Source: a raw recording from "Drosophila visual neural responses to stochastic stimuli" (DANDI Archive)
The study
The authors image neurons of the motion-detection circuit in the optic lobe of living fruit flies viewing visual stimuli. They alter ion channel expression in single cell types to ask how the timing of excitatory and inhibitory inputs to the direction-selective T4 and T5 cells sets the speed tuning of motion detection.

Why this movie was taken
It is one of many recordings collected to measure the response dynamics of individual cell types with and without manipulation. This is a female control fly, no manipulation listed (Tm3_ArcLD). Two-photon imaging (930 nm excitation) shows Tm3 neurons, excitatory medulla inputs to T4, carrying the voltage indicator ArcLight, which dims slightly on depolarisation. One grey panel: fluorescence, fixed contrast, gamma 0.8, 1 px smoothing, enlarged 2x. The excerpt is raw frames 3151-3930 of 10060, 4 averaged per frame, about 0.31 s apart, 0 to 59.69 s if the stated 13 Hz is right (a header says 3 Hz). Stimulus content and times are not stored; scale and orientation are unknown. Frames appear already motion-corrected, which can leave black margins and jumps; bleaching is uncorrected. Stripes or uniform flicker are probably stray stimulus light. Averaging hides fast signals, and voltage signals may be too small to see. The clip was not chosen for its content and may be uneventful.

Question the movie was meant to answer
Does Tm3 ArcLight fluorescence change over time during a visual-stimulus session in a control fly, and if so where and how?

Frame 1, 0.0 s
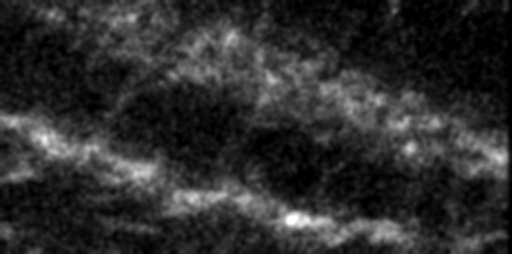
Tm3 neurons carry light-increment (ON) signals through the columns of the fly's medulla. In other work, photoreceptors signal to the lamina neuron L1, whose glutamatergic output inverts the sign, so Tm3 depolarises when its patch of the visual field brightens. Tm3 then releases acetylcholine onto T4 dendrites in medulla layer M10, where T4 compares this fast excitation with signals from neighbouring points, including inhibition from Mi4, C3 and CT1, to compute motion direction. The recording probes the timing of that voltage signal in a control fly. ArcLight sits in the Tm3 membrane and should dim slightly as the cells depolarise.

Here the Tm3 arbors form two roughly parallel bands, one broad and patchy, the other narrower and brighter, as expected where many columnar cells branch at the same depths. They are probably distal medulla arbors and proximal arbors near M9/M10, though which is which cannot be settled without orientation. The gap between them is dim, crossed by a few faint strands that may be connecting neurites. Brighter patches probably reflect densely packed membrane or stronger expression rather than activity. One frame gives no baseline, so it cannot show whether the cells are at rest or responding.

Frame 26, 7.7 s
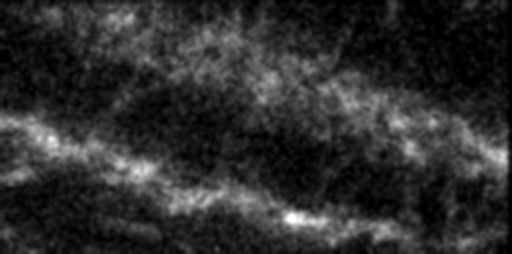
Tm3 arbors in the broad band dim by about 4% from 4.3 to 6.2 s and then recover, while the narrower band falls by less than 2%. ArcLight would dim this way on depolarisation, but the change is not clean. At 5.8 s the clump beside the main break in the narrower band drops about 19% below its neighbouring frames, yet the brightest clump does not dim, and both bands blur more across the layers than along them. Tissue moving across the layers during the averaged frames explains the blur and probably part of the dimming, though a small voltage response in the broad band cannot be excluded.

Otherwise both bands keep their shape, which supports reading the bright patches as dense or strongly labelled membrane rather than active cells. Thin strands in the gap recur in the same places, so they are probably Tm3 neurites linking the two layers, fading in and out with photon noise. In other work Tm3 responds selectively to brightening with depolarisation (PMC6845231), and 0.31 s averaging would blunt a fast transient. If the stimulus varied across space, neighbouring columns would respond at different times, leaving little band-wide change.

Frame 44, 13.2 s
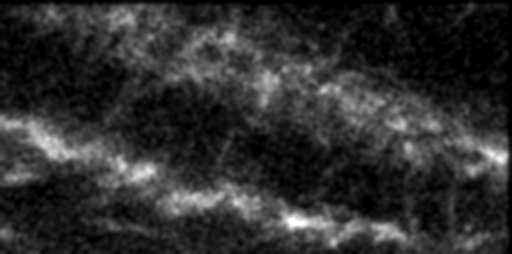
The Tm3 arbors brighten slightly and together: between 10.5 and 13.2 s both bands are about 3% brighter than over the preceding three seconds. ArcLight brightens when cells hyperpolarise, so a small shared hyperpolarisation is possible. However, the rise differs among clumps and is barely larger than the ordinary frame-to-frame scatter of about 2%, so a slight change in focus or illumination is at least as likely. A sustained depolarisation across many cells would have dimmed both bands and is not seen, and there is no obvious loss of signal from bleaching.

By the end, a few thin strands crossing the gap steeply stand out more clearly, as expected for single Tm3 neurites carrying signals between layers. The broad band contains a small ring of arbor around a dim centre. Averaging many frames strengthens rather than erases such rings, so they are probably part of the arbor's structure. The dim centres may hold processes of unlabelled cells. In M9/M10, Tm3 processes are known to run in the spaces between columns marked by Mi1 (PMC5435463), although this band may be a different layer.

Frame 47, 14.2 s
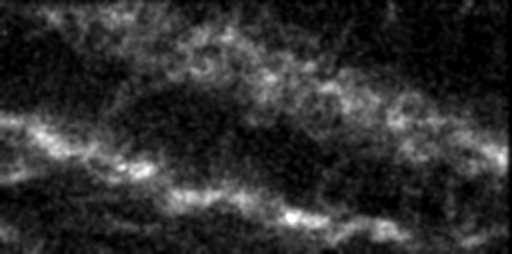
The Tm3 arbors show no clear voltage response over this second. Both bands keep their place and overall brightness. The bright arbor patch at one end of the broad band looks somewhat dimmer and more compact at the end than at the start. ArcLight dimming could mean local depolarisation, but the patch also changes shape, and neighbouring arbors reshuffle by a similar amount from moment to moment. Low photon counts or slight tissue movement explain this at least as well, especially at the edge of the imaged field.

One steep strand below this patch recurs in nearly the same place despite fading, which supports a real Tm3 neurite, while fainter strands are lost in the noise. The ring in the broad band changes outline within the second. This is probably photon noise redrawing the arbor's edge, because the coarser texture of the band stays in place from frame to frame. The ring-like mesh is therefore probably real arbor, though what fills its dim centres is still a guess.

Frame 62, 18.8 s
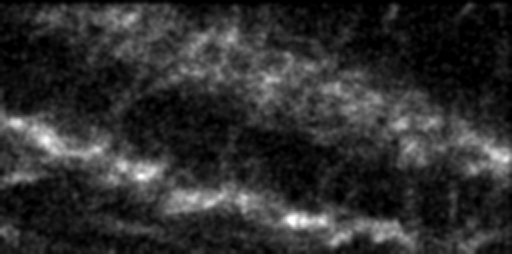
The Tm3 population again shows no resolvable voltage response over these 4.6 s. Both bands of arbors hold their brightness, and the small bright spots in the broad band rearrange from moment to moment without a shared or lasting dimming of ArcLight, so a large depolarisation held for seconds remains unlikely. Brief responses in single columns could still be averaged away.

The bright arbor patch at the end of the broad band persists throughout. What changes is mainly how much of it lies inside the field, as small alignment shifts move the edge. That weakens the possible local depolarisation raised in the last note.

Below that end of the broad band, two steep strands recur side by side in the same places, the one nearer the edge being clearer and the other often close to noise. Their persistence supports two separate Tm3 neurites, probably in different columns, each carrying signals between the layers. Their fading probably reflects few photons from thin processes rather than voltage.

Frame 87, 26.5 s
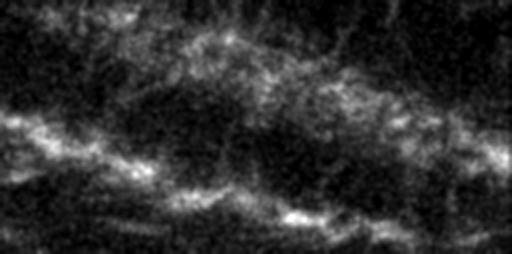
The Tm3 population shows no resolvable voltage response over these 7.7 s: both bands of arbors keep their overall brightness, with no shared or lasting ArcLight dimming. The dim breaks between clumps of the narrower band look more or less filled from frame to frame, but their depth shows no clear lasting change, so nothing here calls for a change in voltage or in connection between the clumps. Photon noise and slight tissue movement are enough to explain it.

Thin processes also recur on the outer side of the broad band, away from the gap. In other work, Tm cell bodies lie in the medulla cortex and send axons through the medulla layers toward the lobula (PMC6797552); Tm3 has wide collaterals in M1 and M5 as well as processes in M9/M10 (PMC5435463). These outer strands, together with the bands' different widths, make it more likely that the broad band is distal and the narrower one proximal, where Tm3 contacts T4, though no cell body is visible to confirm this.

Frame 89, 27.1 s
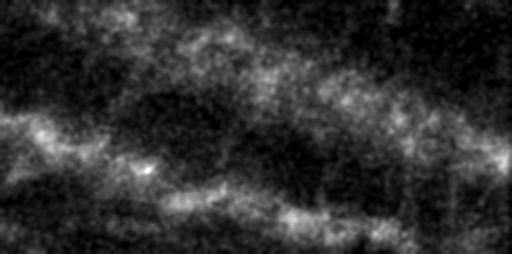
Brain tissue probably moved across the medulla layers within about 0.3 s, smearing the Tm3 arbors in the averaged frames; a voltage response is the less likely reading. The narrower band is still crisp at 26.8 s, but by 27.1 s its brightest clump falls about 20% below its neighbouring frames while light from the whole field stays within about 1%, so fluorescence is spread rather than lost. The blur is stronger across the layers than along them. The side branch at the end of the band spreads toward the main band, and the thin process beyond the band, which lies along the smearing's weaker axis, blurs, as movement in that direction would do. Depolarisation should dim ArcLight without redistributing its light. The broad band loses fine texture at the same moment.

A movement of the fly could cause this, though a brief dimming or a small depth change hidden beneath it cannot be excluded. The blurred process lies on the side where Tm3 axons would leave for the lobula if the narrower band is proximal, so it may be such an axon, but one faint segment cannot confirm that.

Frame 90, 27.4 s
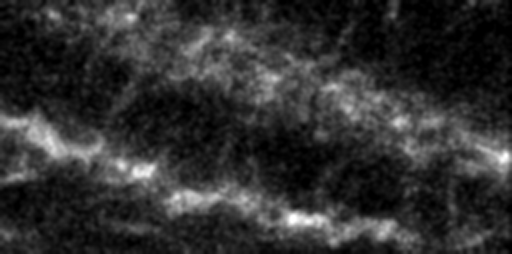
The brain tissue seems to have settled back after a brief movement. Within about 0.3 s the clumps of the narrower band regain crisp edges and brightness, the brightest one returning to its level at 26.5 to 26.8 s, its side branch lies flat again, and the thin process beyond the band reappears. A Tm3 voltage transient could also reverse this quickly, but ArcLight brightening would not restore the shape of the arbors, whereas the end of a smear during the averaged frames restores both together.

The broad band sharpens too: its end patch resolves into a thin process leading to a compact bright spot, perhaps a neurite meeting a dense arbor. A slanting strand in the gap is also clearer, consistent with a Tm3 neurite between layers. The recovery of the process beyond the narrower band makes it more likely to be a real neurite, though still not certainly an axon. Any small voltage response remains unresolved.

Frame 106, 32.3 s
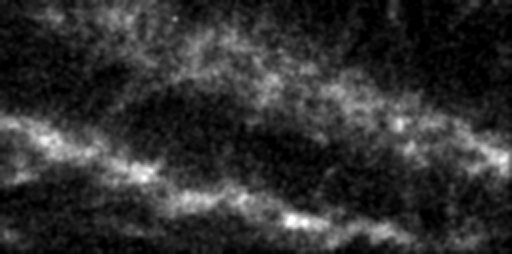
The Tm3 population shows no sustained voltage response over these 4.9 s. The brightest clump of the narrower band dims by about 11% at 29.8 s and recovers by 30.5 s. ArcLight would dim this way if those arbors depolarised, but the neighbouring clumps do not dim with it at that moment and single clumps often scatter by about 5% between frames, so noise or slight movement is at least as likely.

At 32.3 s both bands are briefly 6 to 8% brighter than average, the highest moment of this stretch, with several clumps of the narrower band brightening together. A shared hyperpolarisation would brighten ArcLight, but a rise lasting a single averaged frame could equally come from illumination or detection, and no stimulus time is available to decide. The break in the narrower band is as dim as usual.

A slanting strand in the gap is clear at 28.9 s, weak at 29.8 s and partly back in the same place by 31.4 s. That recurrence supports a real Tm3 neurite, probably linking the two layers, with its visibility in any one frame set largely by photon noise.

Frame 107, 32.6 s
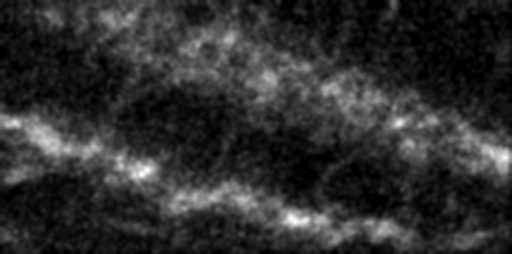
The Tm3 bands lose most of their momentary brightness of 32.3 s, returning to near their usual level within a third of a second. ArcLight dimming from depolarisation could contribute, but the arbors are only coming down from a brief peak, so a change in illumination or slight movement explains it as well. In the narrower band, the side-branch half is rounder while staying about as bright, and its outline changes as much as expected from photon noise.

The slanting strand in the gap is easier to follow here than in most frames, as a faint curve toward the broad band, and the steep mid-gap strand is also clear. Their return to the same places supports real Tm3 neurites linking the layers. The broad band's larger patches persist.

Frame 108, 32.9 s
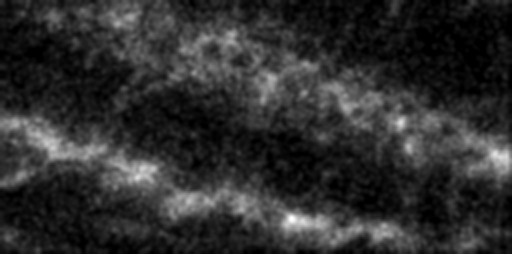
The brain tissue probably moved across the layers again within this third of a second, much as at 27.1 s, and no separate Tm3 voltage response can be resolved. Four clumps of the narrower band, including the brightest, fall 11 to 14% below their neighbouring frames, and the band as a whole falls about 7%, against 3% for the broad band. Shared ArcLight dimming of this kind is what a brief depolarisation in the narrower band would look like. However, the arbors blur at the same time, more across the layers than along them, and the clump at the far end of the band does not dim, so smearing by movement is more likely than voltage alone.

The thin process beyond the band, which runs along the layers, fades as much as at any time so far, and the slanting and mid-gap strands are also hard to follow, as expected from blurring. Paired bright spots in the broad band stay compact, so the displacement was smaller than at 27.1 s. A small dimming could still be hidden beneath this movement.

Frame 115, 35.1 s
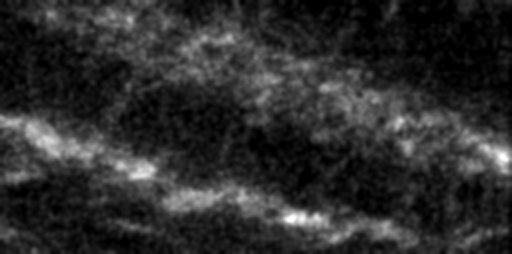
The brain tissue probably came to rest within about 0.3 s, and the Tm3 population then shows no resolvable sustained voltage response up to 35.1 s. By 33.2 s the clumps of the narrower band regain crisp edges and their brightness, and the process beyond the band is traceable again and persists. Arbors regaining their shape together with their brightness fit the end of a movement better than repolarisation alone. The brightest clump varies in outline but stays bright, so a large depolarisation lasting seconds is unlikely there.

In the middle of the gap, the thin, steep strand nearly lost at 32.9 s is visible again from 33.2 to 33.5 s and recurs in the same place, though often only in part. It is probably a Tm3 neurite linking the layers, dim because so little membrane lies in focus. Short strands also recur outside the broad band, modestly supporting its reading as the distal layer, where neurites from the cell bodies would enter.

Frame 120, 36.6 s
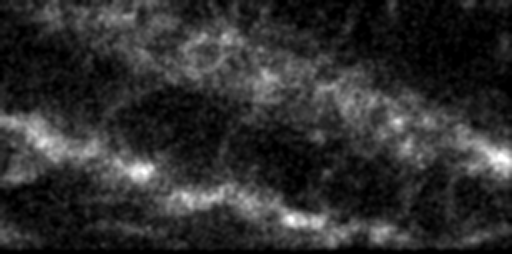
The brain tissue probably shifted near the end of this 1.5 s, changing which Tm3 arbors are in view. The bright end patch of the broad band, near its average until 36.0 s, is 9% above its average for the recording at 36.3 s and 22% above it by 36.6 s. The clump at the far end of the narrower band falls about 15% below its average at the same moment. Opposite changes in two groups of arbors could mean local hyperpolarisation and depolarisation, but a blank margin from motion correction appears at 36.6 s, so displacement is the simpler cause. The clump beside the main break brightens and rounds, the brightest clump loses some peak, and the side branch spreads toward the main band, all without a change in either band's total brightness.

The curved strand joining the broad band, the steep mid-gap strand and the pair below the end patch come and go in the same places, supporting separate Tm3 neurites crossing between layers. A ring of arbor around a dim centre is clear in the broad band at 36.6 s, in a part of the mesh that has been ring-like before. It may surround unlabelled processes, but nothing here shows what fills it.

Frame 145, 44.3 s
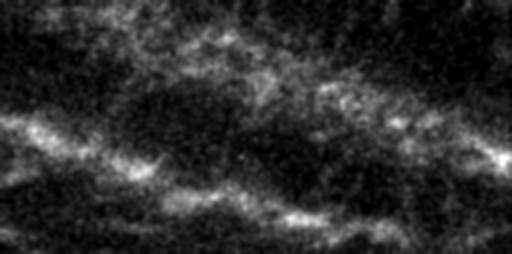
The imaged plane has probably settled slightly differently, and the Tm3 arbors hold the change. From 36.6 to 42.2 s the end patch of the broad band averages about 12% brighter than over the previous six seconds, while the clump at the far end of the narrower band averages about 10% dimmer and the brightest clump about 6% dimmer. The two bands as wholes change by 2% or less. ArcLight brightening in one place and dimming in another could reflect local voltage, but the change began with a correction jump and is uneven along the layers, so a lasting small shift or tilt of the tissue is more likely. A large depolarisation shared by both bands is not seen. At 42.2 s both bands are briefly 6 to 7% brighter for one frame; illumination, movement or voltage could do this.

The side branch and the process beyond the narrower band keep varying. A slanting strand between the broad band and the narrower band shows at 37.8, 41.8 and 43.1 s, and an outer strand recurs beyond the broad band. Both are probably Tm3 neurites, the outer one perhaps leading toward cell bodies. The ring-like mesh of the broad band remains when frames are averaged, so it is probably real arbor, but what lies inside the rings is a guess.

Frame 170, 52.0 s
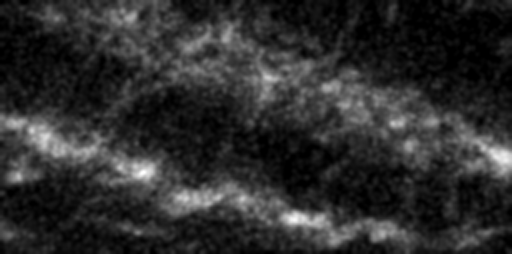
The Tm3 population again shows no resolvable voltage response over these 7.7 s. Both bands of arbors keep their overall brightness, and the brightest clump of the narrower band stays bright throughout, so a large, sustained depolarisation there remains unlikely. The end patch of the broad band is bright and compact through 48.0 s and broader with a softer peak by 52.0 s. ArcLight dimming could contribute, but the patch has varied this way before at the field edge, so slight tissue movement is as likely.

The thin processes are more informative. A slanting strand reaches close to the brightest clump at 48.0 s, the steep mid-gap strand shows at 45.5 and 50.8 s, and the curved strand leaving the broad band recurs, looking double at 50.8 s. These are probably Tm3 neurites carrying signals between layers, with the double one perhaps two neurites running together. An outer strand beyond the broad band also recurs, consistent with that band being distal.

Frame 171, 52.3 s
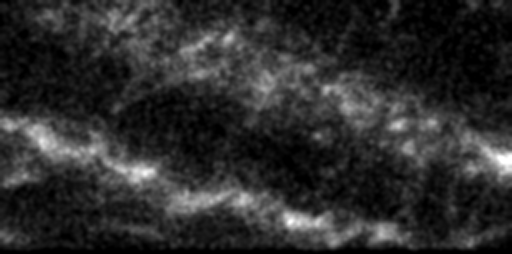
The brain tissue probably shifted slightly within this third of a second, and the Tm3 population shows no shared voltage response: the brightness of both bands changes by about 1% or less. The end patch of the broad band looks brighter and more compact, although its mean brightness rises only a little, so the softer peak at 52.0 s was momentary. The brightest clump of the narrower band dims by about 8%. ArcLight dimming from local depolarisation could contribute, but a thin blank margin from motion correction appears at the same moment, as it did at 36.6 s, and the neighbouring clumps do not dim with it. Movement is therefore the simpler cause, although a small local voltage change could be hidden beneath it.

The curved strand, the steep pair below the end patch and the outer strand remain near their usual strength, while the slanting strand is weaker than a moment before. Single frames of such dim processes vary mainly with photon noise, so they do not show which depth is now in focus.

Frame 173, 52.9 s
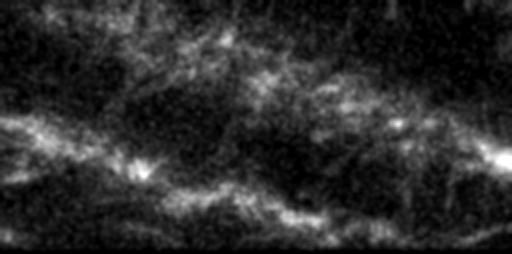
The tissue probably stays displaced over these 0.6 s, and Tm3 arbors near the two ends of the field change in opposite directions. The clump at the far end of the narrower band, near its average at 52.3 s, falls to about 24% below it by 52.9 s, and the brightest clump stays 9 to 13% below. The end patch of the broad band meanwhile rises to about 25% above its average. ArcLight dimming from depolarisation could contribute in the narrower band, but the blank margin from motion correction persists through these frames. The same pairing, patch brighter and far-end clump dimmer, appeared with the margin at 36.6 s, which favours movement. The broad band as a whole does not change, arguing against a large shared depolarisation.

The steep pair below the end patch emerges as two separate lines by 52.9 s, in its familiar place, so these are probably separate Tm3 neurites carrying signals between layers. The mid-gap and slanting strands are weaker than usual here, so this is not a general gain in the gap's neurites. The outer strand is clear at 52.6 s and weaker at 52.9 s, within its usual variation.

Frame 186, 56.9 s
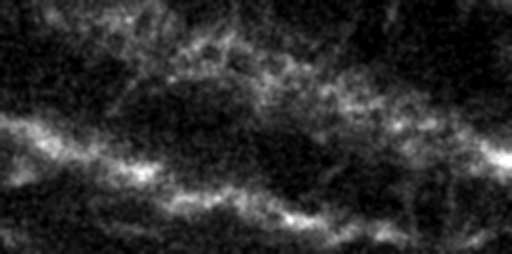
The narrower band of Tm3 arbors stays slightly dim over these 4 s, averaging about 4% below its mean for the recording and reaching 7% below it near 54 s, whereas the broad band averages about 2% below. ArcLight dimming lasting seconds is what a sustained depolarisation would produce, so this deserves attention. But it is concentrated in the brightest clump, about 8% down, and the far-end clump, about 13% down, while the clump beside the main break and the end patch of the broad band stay at or above average. It also began with a correction jump, so a shift of the tissue is the more likely cause, with a local voltage change or some bleaching not excluded. The side branch alternates between diffuse and compact, with a bright core at 55.7 s that is gone by 56.9 s, which may be noise or slight movement.

Different Tm3 neurites are clearest at different moments: a slanting strand nearly spans the gap at 54.2 s, the curved strand looks double at 54.8 s, and the steep pair is clear at 56.9 s. Averaging many frames shows two lines converging at the curved strand, supporting two neurites running together. Rings around dim centres at 56.9 s match the mesh seen in averaged frames, so they are probably arbor; what fills them is a guess.

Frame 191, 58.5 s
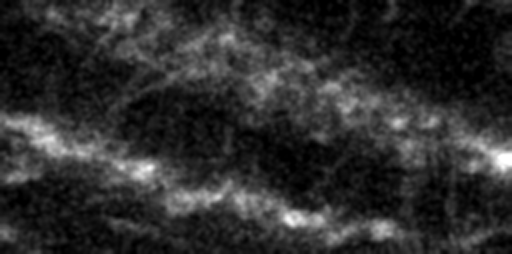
The narrower band of Tm3 arbors remains slightly dim over these 1.6 s, with its brightest clump lowest at 58.2 s, about 14% down, before partly recovering by 58.5 s. ArcLight dimming from local depolarisation could contribute, but this clump has been low since the tissue shifted near 52.3 s, and the clump beside the main break stays at or above average. Movement therefore remains the simpler reading. The end patch of the broad band stays bright and compact, which argues against depolarisation there.

The curved strand becomes a nearly continuous line into the broad band by 58.5 s, and the steep mid-gap strand recurs in its usual place, strengthening both as probable Tm3 neurites between layers. The steep pair below the end patch is also visible at 58.5 s, but finer parallel lines beside it may be stripe artefact, so they should not be counted as additional neurites.

A ring is clear elsewhere in the broad band at 57.8 s. Its outline is harder to see by 58.2 s, but a ring lies at that place when frames are averaged, so the arbor itself probably persists and only its visibility varies. Unlabelled processes inside remain a guess.

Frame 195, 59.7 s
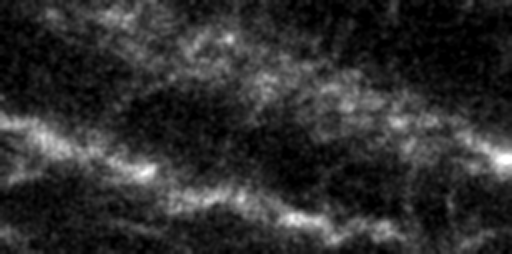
The narrower band of Tm3 arbors returns to near its mean brightness in this last 1.2 s. Its brightest clump climbs from 4% below average at 58.5 s to 8% above at 59.4 s, then drops to 4% below at 59.7 s, losing its sharp peak. ArcLight could brighten on repolarisation and dim again on depolarisation, but the clump beside the break stays bright and fine structure softens at the end, so a small movement or photon noise is at least as likely, and the clip ends before recovery could be tested. A slanting neurite is clearest at 59.1 s, running from mid-gap almost to that clump along the route seen at 48.0 and 54.2 s, then weaker at 59.4 and 59.7 s. It is probably a Tm3 process carrying signals between layers.

Over the whole minute, no large dimming is shared and held by both bands. The lasting changes are local: the end patch of the broad band became brighter after about 36.3 s, and the far end of the narrower band became dimmer. Tm3 may still have responded: both bands fluctuate by about 2% from frame to frame, and fast transients of a few percent could be lost in this and in averaging. Without stimulus times they cannot be recovered by aligning repeats.

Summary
Tm3 neurons carry brightening (ON) signals from the lamina, chiefly through L1, to T4 dendrites in medulla layer M10. T4 compares this excitation with signals from neighbouring points to compute motion direction. ArcLight in the Tm3 membrane should dim slightly on depolarisation. The arbors form a broad, patchy band, probably distal, and a narrower, brighter one, probably proximal near M9/M10. Thin neurites cross between them along fixed routes, which stand out when frames are averaged; fading of a single strand in one frame is mostly photon noise.

From 0 to 59.7 s both bands keep their layout and their overall brightness to within a few percent. Tissue movement probably explains the largest brief changes: at 27.1 s, and less strongly at 5.8 and 32.9 s, the arbors smear across the layers within one averaged frame. A longer change begins at about 36.3 s: the end patch of the broad band becomes some 12% brighter than in the six seconds before and stays bright, while the far end of the narrower band dims. Blank margins from motion correction accompany this at 36.6 s and again from 52.3 s.

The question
The movie answers this only partly. Tm3 fluorescence does change, but no change can be assigned to voltage. Both bands fluctuate by about 2% from frame to frame, partly together, more than photon noise alone; two other control flies behave similarly (1.3 and 2.6%), and illumination, movement and voltage cannot be told apart. Slower changes are small: the broad band dims about 4% from 4.3 to 6.2 s, both bands brighten about 3% from 10.5 to 13.2 s, and the narrower band dims about 4% from 53 to 58 s, mainly in its brightest and far-end clumps. Some of these accompany movement. A large depolarisation held for seconds in both bands is unlikely. The broad band shows no net decline over the minute, and the narrower band's slight decline is uneven, so bleaching is small. Responses of a few percent and fast transients remain possible; traces aligned to stimulus times are needed.

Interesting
First, the arbors smear mainly across the layers (27.1 s) and the field shifts more lastingly after 36.3 s. I am fairly confident of movement, but its cause is a guess: walking, muscle contraction or another body movement. Filming the fly while imaging a voltage-insensitive red membrane marker would test this and separate motion from voltage.

Second, the broad band is a mesh of rings around dim centres, clear at 36.6 and 57.8 s and present in the same places when each quarter of the recording is averaged. The rings are probably real Tm3 arbor. In M9/M10, Tm3 processes lie between the columns marked by Mi1 and do not map onto single columns (PMC5435463); whether a similar arrangement explains these rings, or the clumps of the narrower band, is uncertain. A column marker with a z-stack would show it.

Third, thin processes lie outside both bands: a segment beyond the narrower band and strands beyond the broad one (both at 26.5 s). They could be axons leaving for the lobula and neurites leading to cell bodies. Confidence is high that they are real, since they stand out in the average, but lower for their identities. Tracing single labelled Tm3 cells through a z-stack would test this and settle which band is proximal.

